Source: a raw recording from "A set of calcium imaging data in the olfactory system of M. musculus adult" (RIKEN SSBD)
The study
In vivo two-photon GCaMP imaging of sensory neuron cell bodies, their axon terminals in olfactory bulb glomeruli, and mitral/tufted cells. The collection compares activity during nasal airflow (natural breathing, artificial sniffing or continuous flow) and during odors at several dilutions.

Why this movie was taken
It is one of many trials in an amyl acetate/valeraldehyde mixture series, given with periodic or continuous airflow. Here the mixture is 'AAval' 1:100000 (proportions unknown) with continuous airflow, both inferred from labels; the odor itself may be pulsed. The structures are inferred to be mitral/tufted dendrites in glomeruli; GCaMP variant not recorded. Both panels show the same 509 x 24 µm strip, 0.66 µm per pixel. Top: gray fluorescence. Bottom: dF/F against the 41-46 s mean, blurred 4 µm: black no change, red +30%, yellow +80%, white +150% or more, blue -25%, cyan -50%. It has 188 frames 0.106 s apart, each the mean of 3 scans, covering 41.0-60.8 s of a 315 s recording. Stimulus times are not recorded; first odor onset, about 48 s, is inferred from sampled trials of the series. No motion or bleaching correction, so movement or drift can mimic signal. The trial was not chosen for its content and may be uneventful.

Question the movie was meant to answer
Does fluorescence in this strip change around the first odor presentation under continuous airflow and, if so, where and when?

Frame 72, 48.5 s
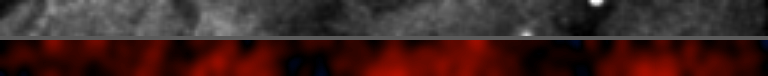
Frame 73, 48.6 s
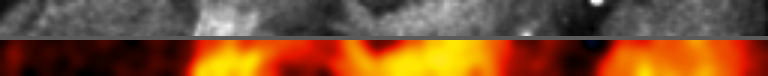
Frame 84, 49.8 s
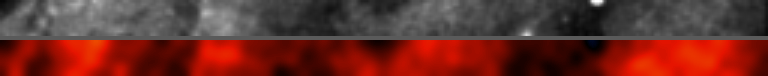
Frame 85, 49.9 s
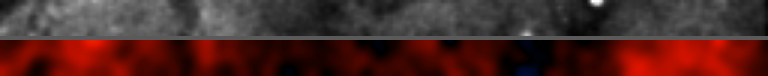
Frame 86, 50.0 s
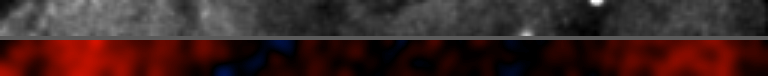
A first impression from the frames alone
One glomerulus answers the odor late, cresting while its neighbours are in trough or decline. Seen: at 48.8 and 49.5 s three responders are near their peaks while this territory is only slightly above baseline. The notes measured its crests at 49.1 s (about 23%) and 49.8 s (about 21%), during the neighbours' trough and fall. At 49.8-50.0 s it is among the brightest parts of the ratio map. Known: periglomerular and short-axon cells can inhibit dendrites and axon terminals across glomeruli. Inference: a weakly driven glomerulus may be shut down while strong neighbours fire and released between volleys. A delayed low-affinity input or a local depth shift could also give this. Only two alternations occur, and the other steady-flow trial reportedly lacked clear opposition.

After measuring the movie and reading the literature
One weak glomerulus peaks between its neighbours' peaks
In 1 of 4 trials, a weakly responding patch of the mouse olfactory bulb brightened twice, each time about 0.2-0.4 s after its strongly responding neighbours peaked; the other three trials did not show this clear alternation, and its cause could be a delay, inhibition or chance timing.

The test that would decide this, the other five odor presentations in each recording, could not be run. What follows rests on one burst, in 1 of 4 movies.

The observation itself is real. Three strong glomeruli fire two volleys, peaking near 48.8 and 49.4 s. The far territory stays low through both, crests at 49.06 s as they enter their trough, and at 49.80 s as they fall, and outlasts them to about 50.1 s. Both crests are about 43% in its core, against a baseline SD of 4.6% and a largest peak outside the odor of 21%. All quadrants brighten together. Lateral movement is negligible and no frames repeat. Scatter would be in phase, and subtracting it leaves the crests. Averaging three scans is too brief to create the lag.

The crests' size is secure; their phase is less so. No surrogate window (0 of 256) reached the alternation contrast, but once amplitude is removed 5.9% do.

It did not repeat, in 0 of 3 other movies. The other steady-flow trial, with the sister blend, gives one broad hump positively correlated with neighbours; both periodic trials are weak and in phase. None is an exact repeat.

On cause, a delayed copy of the neighbours at 0.32 s fits with R2 0.60. Suppression with an immediate odor-on step reaches 0.33, and with a delayed step 0.61, so the models tie. In that tied fit the suppressive term is only -0.028 and vanishes or turns positive when single neighbours are used, so delay does most of the work. Three results count against delay: the two lags are unequal, the territory begins to rise by 48.42 s (1.8 SD), no later than its neighbours, and neither periodic trial shows it. The periodic trials count against suppression too, because equally strong volleys meet in-phase signal there.

I favour a weak, delayed response (about 45%) over chance timing of its own events (25%), suppression and release (15%) and depth movement (7%). The mechanism is untested.

Glomerulus-specific latencies are documented, and suppression of late glomeruli's output cells by early ones is reported with optogenetics in PMC12236928, the nearest paper opened. What remains new is a single alternation under steady airflow. The record has no paper text, and the probable source, Iwata and colleagues 2017, was seen only as a citation. A fixed lag across further presentations would favour delay; crests that follow altered neighbour volleys would favour release.

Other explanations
1. Chance timing of the territory's own events, enlarged during odor (about 25%). For: it has such events in both steady-flow trials; only one burst; amplitude-free tests give 5.9%. Against: crests are twice the largest event outside the odor in this trial.
2. Suppression by strong neighbours and release between volleys (about 15%). For: the sign within the burst; an immediate odor-on step minus 0.118 x neighbours fits with R2 0.33, and a step delayed 0.21 s reaches 0.61 (1.1% of surrogates). Against: in that better fit the suppressive coefficient is only -0.028, and it is about 0 or positive when B, C or D is used alone. Periodic trials have equally strong volleys and in-phase signal. Neighbours do not clearly dip around spontaneous events (only 10). No manipulation of inhibition exists.
3. Depth or lateral movement (about 7%). For: the whole core moves together; depth cannot be tested. Against: lateral shift is negligible, and no such odor-timed crest appears in the other trials.
4. Scatter from neighbours (under 3% for the crests): it would be in phase, and accounts for part of the early rise and right flank.

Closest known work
Nearest opened: PMC12236928 (passages read): mitral/tufted cells of later-activated glomeruli are suppressed by earlier ones for more than 180 ms. Same: late glomeruli and early neighbours. Differs: inhalation-timed, causal optogenetics, output cells. Left as new: only a single-burst alternation in glomerular signal under steady airflow.
PMC6397951 (passages read): juxtaglomerular onset latencies spread over about 150 ms and are set by the glomerulus. Differs: cell type, respiration-timed odor.
PMC8059884 (passages read): glutamate input to mitral/tufted dendrites varies in latency and time course by glomerulus. Differs: glutamate sensor; no steady-flow alternation in the passages read.
PMC6597857 (passages read): inhalation-linked mitral/tufted responses vary in latency beyond sensory input. Differs: single artificial inhalations.
PMC11908152 (opening only, not opened): interglomerular normalization model.
PMC7335155 (opening only, not opened): mixture antagonism in receptor neurons, a possible peripheral cause of a weak response.

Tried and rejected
Repeated frames, saturation and lateral shift do not explain the crests. Movement of only part of the territory was rejected: all quadrants crest together. Scatter as the source of the crests was rejected after subtracting 3% and 6% of the neighbour signal. Standing antagonism was not found: zero-lag correlation before and after odor is -0.18 and -0.06 here, whereas the same measure detects the sniff-locked rhythm in the periodic trials (r 0.6-0.76). After odor A1 also correlates with neighbours when it leads by about 0.4 s (r 0.46), which a delay does not predict. Not testable: depth shift, other presentations, inhibition.

